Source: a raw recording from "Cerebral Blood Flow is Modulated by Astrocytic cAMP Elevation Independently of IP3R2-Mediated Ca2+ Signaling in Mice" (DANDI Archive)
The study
Astrocytes wrap the brain's blood vessels. The authors ask whether a rise in astrocyte cAMP, driven by the light-activated enzyme bPAC, changes vessel diameter in mouse cortex, and whether this needs calcium release through IP3R2. Control mice, IP3R2 knockouts, startle and whisker stimulation serve as comparisons.

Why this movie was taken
It is one of several control-group recordings with 2 min of whisker stimulation, a comparison for the light-driven ones. Male C57BL/6j mouse, about 12 weeks, ketamine-xylazine anaesthesia; somatosensory cortex from above, one-photon macroscope. Albumin-mScarlet labels blood plasma, so surface vessels are bright. Left: fluorescence. Right: smoothed change from the first 20 s (mid-grey none, white brighter, black dimmer; ±6.6%). Bright lines along both walls mean widening, dark lines narrowing; one bright and one dark wall means movement. Even brightening of all vessels can come from background bleaching. 160 frames, 2 s apart (10 raw frames averaged), 0 to 318 s. Stimulus start is not stored; scale not recorded. Small sideways shifts were corrected and broad brightness changes divided out. Nobody chose this recording for what it shows; it may be uneventful.

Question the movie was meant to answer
Do surface vessels change in width or brightness during the recording, and if so which ones, when, and in which direction?

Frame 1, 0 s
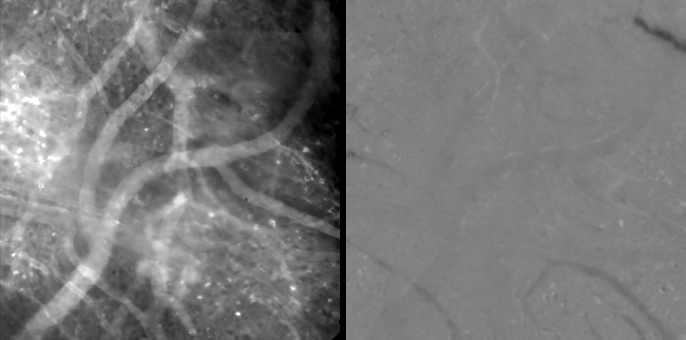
Blood enters this cortex through pial arteries, whose smooth muscle sets diameter, feeds arterioles that dive into the tissue, and drains through thin-walled surface veins. Albumin-mScarlet fills the plasma, so vessel width and plasma volume set the signal, while muscle and astrocytes are unseen. The wide, converging trunk and its tributaries are probably veins, although no marker separates vessel types. In other work, whisker input makes barrel-cortex neurons and astrocytes release dilators such as nitric oxide and prostaglandins, and arteries relax within seconds. This recording tests that natural response without bPAC activation, under ketamine-xylazine, which can dampen it.

The network is near its starting state: most tissue and the trunk's interior match the 20 s reference. Several slender vessels, including an arc below the trunk and one near the far upper edge, are dimmer along their whole length, so they hold less labelled plasma now than on average over the coming 20 s. Slow spontaneous vasomotion of small arteries could explain this, or early dilation; a slight focus change is also possible. The trunk has a faint bright line along one wall only, which favours slight movement over widening. Stimulus timing is unknown, so none of this can be assigned to the whiskers.

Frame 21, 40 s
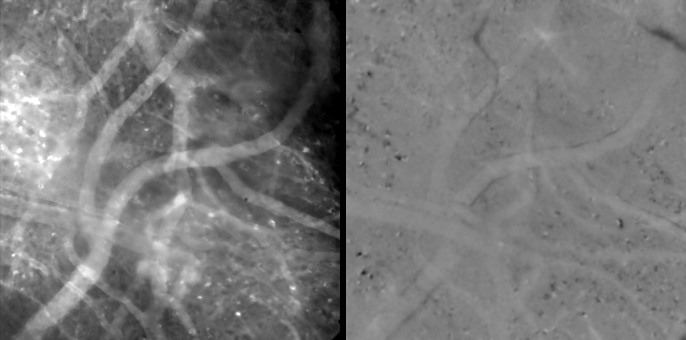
The slender vessels, whose type no marker shows, change their plasma content on different schedules. The one near the far upper edge stays dim until 12 s, fills within one 2 s step at 14 s, holds a weaker plateau to about 36 s and is dim again at 40 s. The arc below the trunk changes by only about 1%: slightly raised at 14–16 s, dim at 18 s and again at 32–34 s, near reference at 40 s. The winding vessel near the top is dim at 14 s, bright at 28–36 s and dim again now, roughly opposing the arc. Reversals in opposite directions argue against a focus change or a single dilation of all of them. Vasomotion could cause them; in anaesthetised mice, smooth-muscle calcium oscillations drive arteriole cycles near 0.1 Hz (PMC10942987). Plasma shifting between vessels is an alternative.

The trunk and its tributaries brighten slowly and evenly from about 26 s, as background bleaching would produce. Beneath that, their widths change slightly together: on average about 1% wider at 18 s and about 1% narrower than at the start by 40 s. This is probably a small passive response to pressure or flow, and too small to call a venous response.

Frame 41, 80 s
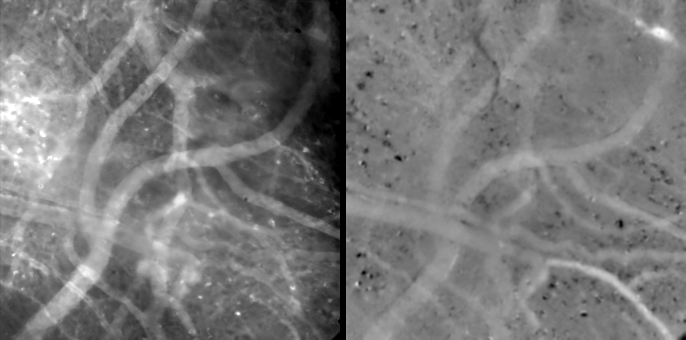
The arc-shaped vessel abruptly begins to carry plasma. It is barely distinguishable from tissue until 44 s, then brightens along its whole length at 46 s together with its side branch and the segment past its bend. Filling is not sustained: it peaks at 56–58 s and 64 s, nearly empties at 68 and 76 s, and refills by 80 s. The side branch shares the fillings at 46, 56 and 62 s. The arc is about half as wide as the trunk, and its signal grows across an almost fixed width without paired bright walls. A change in plasma content, such as filling of a flattened vessel or plasma replacing packed red cells, therefore fits better than dilation of a round artery. An upstream muscle gate could still cause it. The step at 46 s is a candidate local whisker response, but the stimulus time is unknown.

The far upper vessel is weakly filled at 46–56 s, dim at 60–62 s and strongly bright at 72–76 s. The winding vessel is dim to 58 s, raised at 68–76 s and dim at 80 s.

The trunk and tributaries keep brightening evenly. Their widths rise about 1% at 50 s and fall to nearly 2% below the start at 60 s, with no lasting widening.

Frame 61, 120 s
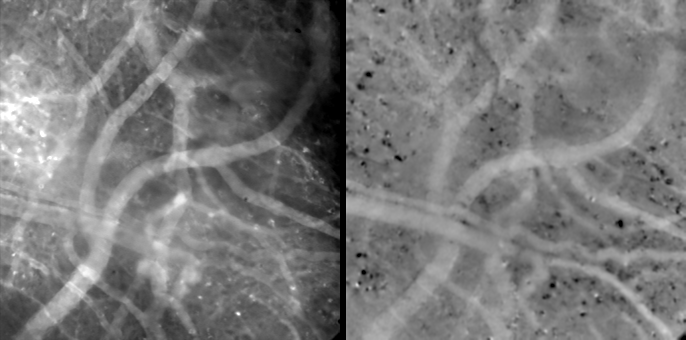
The arc-shaped vessel keeps switching between filled and nearly empty. It is weak from 82 to 90 s, refills within 2 s at 92 s, stays high to 100 s, dips at 102 s, recovers at 104 s and 110–112 s, empties at 116 s and is partly refilled by 120 s. Its side branch fills with it at 92 s and 96–98 s and is nearly empty with it at 116 s, so both probably share an upstream supply. These repeats make the earlier filling look like part of a rapid, irregular alternation rather than one sustained relaxation. A local whisker response remains possible without the stimulus time.

The far upper vessel is bright at 92–98 s, weaker at 100–108 s, dim at 110–112 s, briefly bright at 116 s and near reference at 118–120 s. The winding vessel is dim at 80–88 s and 94–96 s, slightly raised around 102–104 s and dim again from 110 s.

The trunk, its tributaries and the broad vessel crossing them brighten further together, consistent with background bleaching. The trunk and tributaries are about 1% wider at 92 s and about 1% narrower at 100 s, when part of the trunk darkens along both walls. The change reverses within seconds, so it is a brief, small narrowing rather than lasting venous constriction.

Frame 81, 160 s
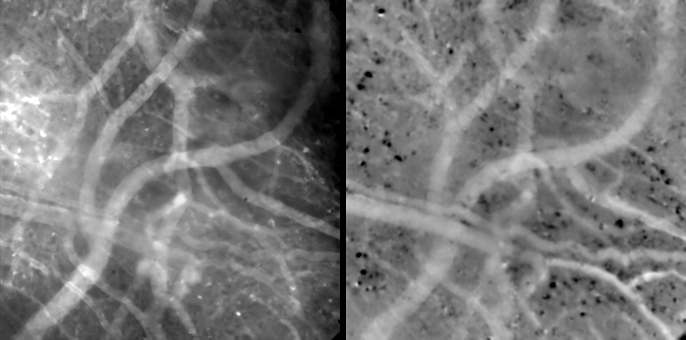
The arc-shaped vessel fills more strongly, then empties abruptly. Its plasma signal is high at 128–134 s, falls by 138–140 s, peaks again at 142–146 s and drops almost to reference within 2 s at 148 s. It refills weakly at 150–152 s, is low at 154 s and recovers from 156 to 160 s. The segment past its bend follows throughout. The side branch is part of the same events, with its own peaks at 132 and 144 s, about 2 s before the main vessel begins to fade; it then stays weak until it fills again at 160 s. Collapse of a filled vessel within 2 s looks more like its supply being cut off or its plasma being displaced than like smooth muscle slowly regaining tone along its whole length. The cause is not visible here.

The far upper vessel is bright at 122–126 s, dim from 134 to 142 s and briefly bright at 144 s, when the arc and side branch are also full. The winding vessel is slightly raised at 138–140 s and 144–148 s.

The trunk and tributaries continue their even brightening. Their widths dip by 1–2% at 144 s and return to about the starting width at 160 s, without lasting widening.

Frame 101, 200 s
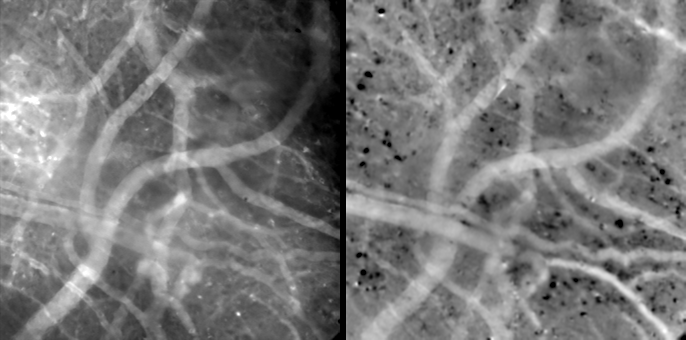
The broad, probably venous vessels show their clearest width change so far: around 190–194 s the trunk and tributaries narrow together by about 3% on average, and most of this has reversed by 198–200 s. Dark lines then lie along both walls in several stretches, although the trunk also shifts slightly sideways. Shared, quickly reversing narrowing is more likely a small fall in venous filling or pressure than local constriction. In anaesthetised mice venules show only small, irregular diameter changes (PMC10942987).

The arc-shaped vessel's plasma signal is high at 164 s, low at 176 s, and strong at 182–188 s and 196–198 s, with a dip at 190 s. The segment past its bend follows. The side branch fades at 172–176 s but fills strongly at 184 s and again at 192 s, so it still takes part in the main vessel's cycles.

The far upper vessel is bright at 164–172 s, weak at 174–178 s, bright at 180–186 s, weak at 188–196 s and bright again from 198 s. Its peaks are roughly 16–18 s apart here, slower than the arc's fluctuations. This regular rhythm makes vasomotion plausible for this vessel, although whisker input could modulate it.

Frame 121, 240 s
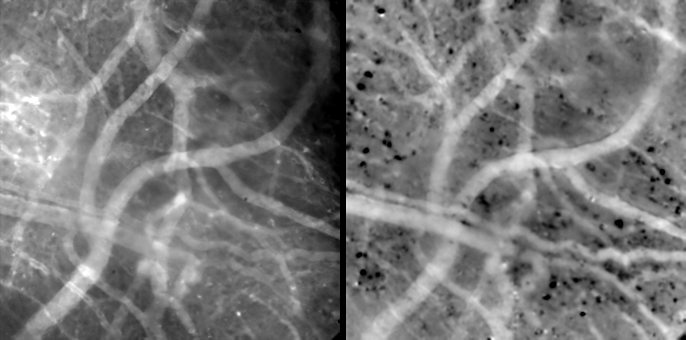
The arc-shaped vessel keeps filling and emptying in quick, irregular steps. Its plasma signal is high at 202–206 s, 212 s, 216 s and 224–226 s, dips at 210, 214, 222 and 230 s, recovers at 236 s and falls to its lowest of the interval at 240 s, still above tissue level. Peaks about 4–12 s apart show no single steady period. The segment past its bend fades with it, and the side branch shares part of the pattern, as expected if one supply feeds the group. The fall at 240 s could be another brief trough or a weakening of a local response; the missing stimulus time leaves both open.

The far upper vessel is bright at 198–204 s, weak at 208–212 s and 220 s, bright with the arc at 224–226 s and bright again at 236–240 s as the arc fades, so the two are not driven strictly together. The winding vessel is raised from 206 to 232 s, highest at 230 s, then falls to near its surroundings at 236 s.

The trunk and tributaries stay evenly raised. Their widths fluctuate together, about 2.5% below the starting width at 206 and 230 s and close to it at 218 s, with no sustained venous change in either direction.

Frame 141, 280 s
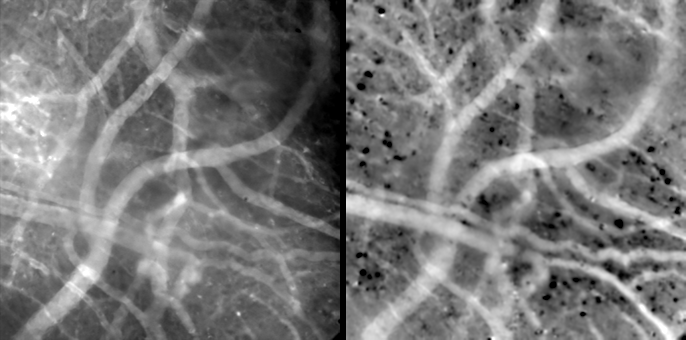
The arc-shaped vessel refills by 242 s, so the low signal at 240 s was another trough. It stays high from 244 to 266 s, strongest at 260 s, then loses more than half its plasma signal by 270 s and refills by 274 s before easing at 280 s. The segment past its bend follows. The side branch is strong at 244–254 s, 260 s and 264 s and falls by 268 s.

The far upper vessel is bright through most of 240–254 s, dips at 256 s, peaks at 260–262 s and drops at 268–270 s as the arc does, but stays low to 274 s while the arc recovers. The winding vessel does the opposite, becoming bright at 262–270 s as the others fade. A shared change in upstream pressure, or plasma diverted between connected routes, could explain opposed changes better than wholly independent muscle rhythms, but no connection between these vessels is visible. A whisker response or a shift in anaesthetic depth cannot be excluded.

The trunk and tributaries are narrowest at 258–260 s, about 3% below their starting width, and recover to within 1% by 274 s. The darkening is strongest on one wall of the trunk, so slight movement adds to the small narrowing.

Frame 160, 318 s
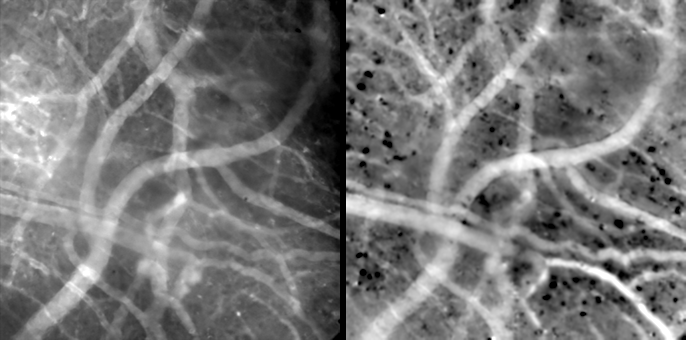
The arc-shaped vessel ends the recording filled more strongly than at any earlier time, after one more abrupt emptying. It is high at 282–286 s, loses more than half its plasma signal by 290 s, refills by 292 s, and peaks at 298, 306, 310 and, strongest of all, 314 s. The segment past its bend follows. The side branch dips at 288 s and 300 s and peaks at 294 s and 314 s, so it shares some but not all of the main vessel's fillings. The far upper vessel is bright at 284–288 s, weak at 296 s and modestly raised afterward. The winding vessel is again bright at 288–292 s, as the arc empties.

The trunk and tributaries stay evenly raised. They narrow together by about 3% at 306 s and partly recover by 310 s, with the darkest line on one trunk wall because slight movement adds to it.

Overall, a few slender vessels repeatedly gain and lose labelled plasma, some in partly shared or opposed patterns, while the broad vessels fluctuate in width by 1–3% without lasting dilation. Vasomotion or pressure changes upstream could drive this, but vessel type and flow are unmarked. Without the stimulus time no response can be assigned to the whiskers.

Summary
Pial arteries set cortical blood supply through smooth-muscle tone, and wider surface veins drain it. No marker separates the two here, so vessel identities are inferred. Labelled plasma shows several slender vessels repeatedly filling and emptying. The arc-shaped vessel below the trunk is barely visible until 44 s, fills abruptly at 46 s, and then alternates irregularly, often within 2–10 s. It is nearly empty at 68, 76, 116, 148 and 154 s, partly empty at 240, 270 and 290 s, and fullest at 314 s. Its segment past the bend follows closely and its side branch partly. The vessel near the far upper edge changes more slowly (bright at 14–18, 72–76, 92–98, 168, 184, 202 and 260 s). The winding vessel near the top tends to do the opposite of the arc. The trunk and tributaries brighten slowly together, consistent with background bleaching, while their widths fluctuate together by about 1–3%. Vasomotion, changing upstream pressure and plasma redistribution are all possible causes.

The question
Partly answered. Brightness changes in a few slender vessels, in both directions. The arc rises from 46 s and is on average higher later, with repeated drops; part of its slow rise is shared with all vessels and fits bleaching. Its signal grows across a nearly fixed width, so this is better described as plasma filling than as proven dilation. The broad vessels widen by about 1% at 18, 50 and 92 s and narrow by about 2–3% at 60, 192–194, 260 and 306 s, each time briefly, with slight sideways movement added. They show no lasting widening. Their slow decline of 1–2% by the end is within what changing background could produce. Whether whisker stimulation caused anything cannot be determined, because its start is unknown. The step at 46 s is the best candidate, but the arc does not return to baseline for good 2 min later and the broad vessels show no lasting step with it.

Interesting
1. The arc gains several-fold contrast at an almost constant width, about half the trunk's, and can fill or empty within 2 s. It may be a flattened vessel that fills, or one where plasma and packed red cells alternate, gated upstream. Sure of the filling, unsure of the mechanism and vessel type. Test: label red cells and smooth muscle, and measure flow and cross-section with two-photon line scans.

2. The winding vessel moves against the others: clearly against a fine zigzag vessel below the trunk (correlation −0.55) and weakly against the arc (about −0.3). Connected routes may exchange flow, or one pressure change may affect them oppositely. Fairly sure of the opposition, unsure of the cause. Test: trace their connections in depth and image flow in both at once.

3. The trunk and tributaries fluctuate in width together by about 1%, unrelated to the arc. Similar shared fluctuations appear in recordings from two other control mice, so they probably reflect ordinary pressure or volume changes rather than a response. Moderately sure, since the changes are small. Test: record blood pressure and breathing alongside full-rate diameter.

4. Spots that were brighter than the tissue at the start darken by 80 s, and nearly all stay dark in place to 318 s while vessels brighten. Immobile fluorophore, perhaps albumin taken up by perivascular or meningeal macrophages, or autofluorescence, may bleach while circulation renews plasma label. Fairly sure of the dimming, unsure of its source. Test: vary the light dose, image mice without the plasma label, and stain for CD206.

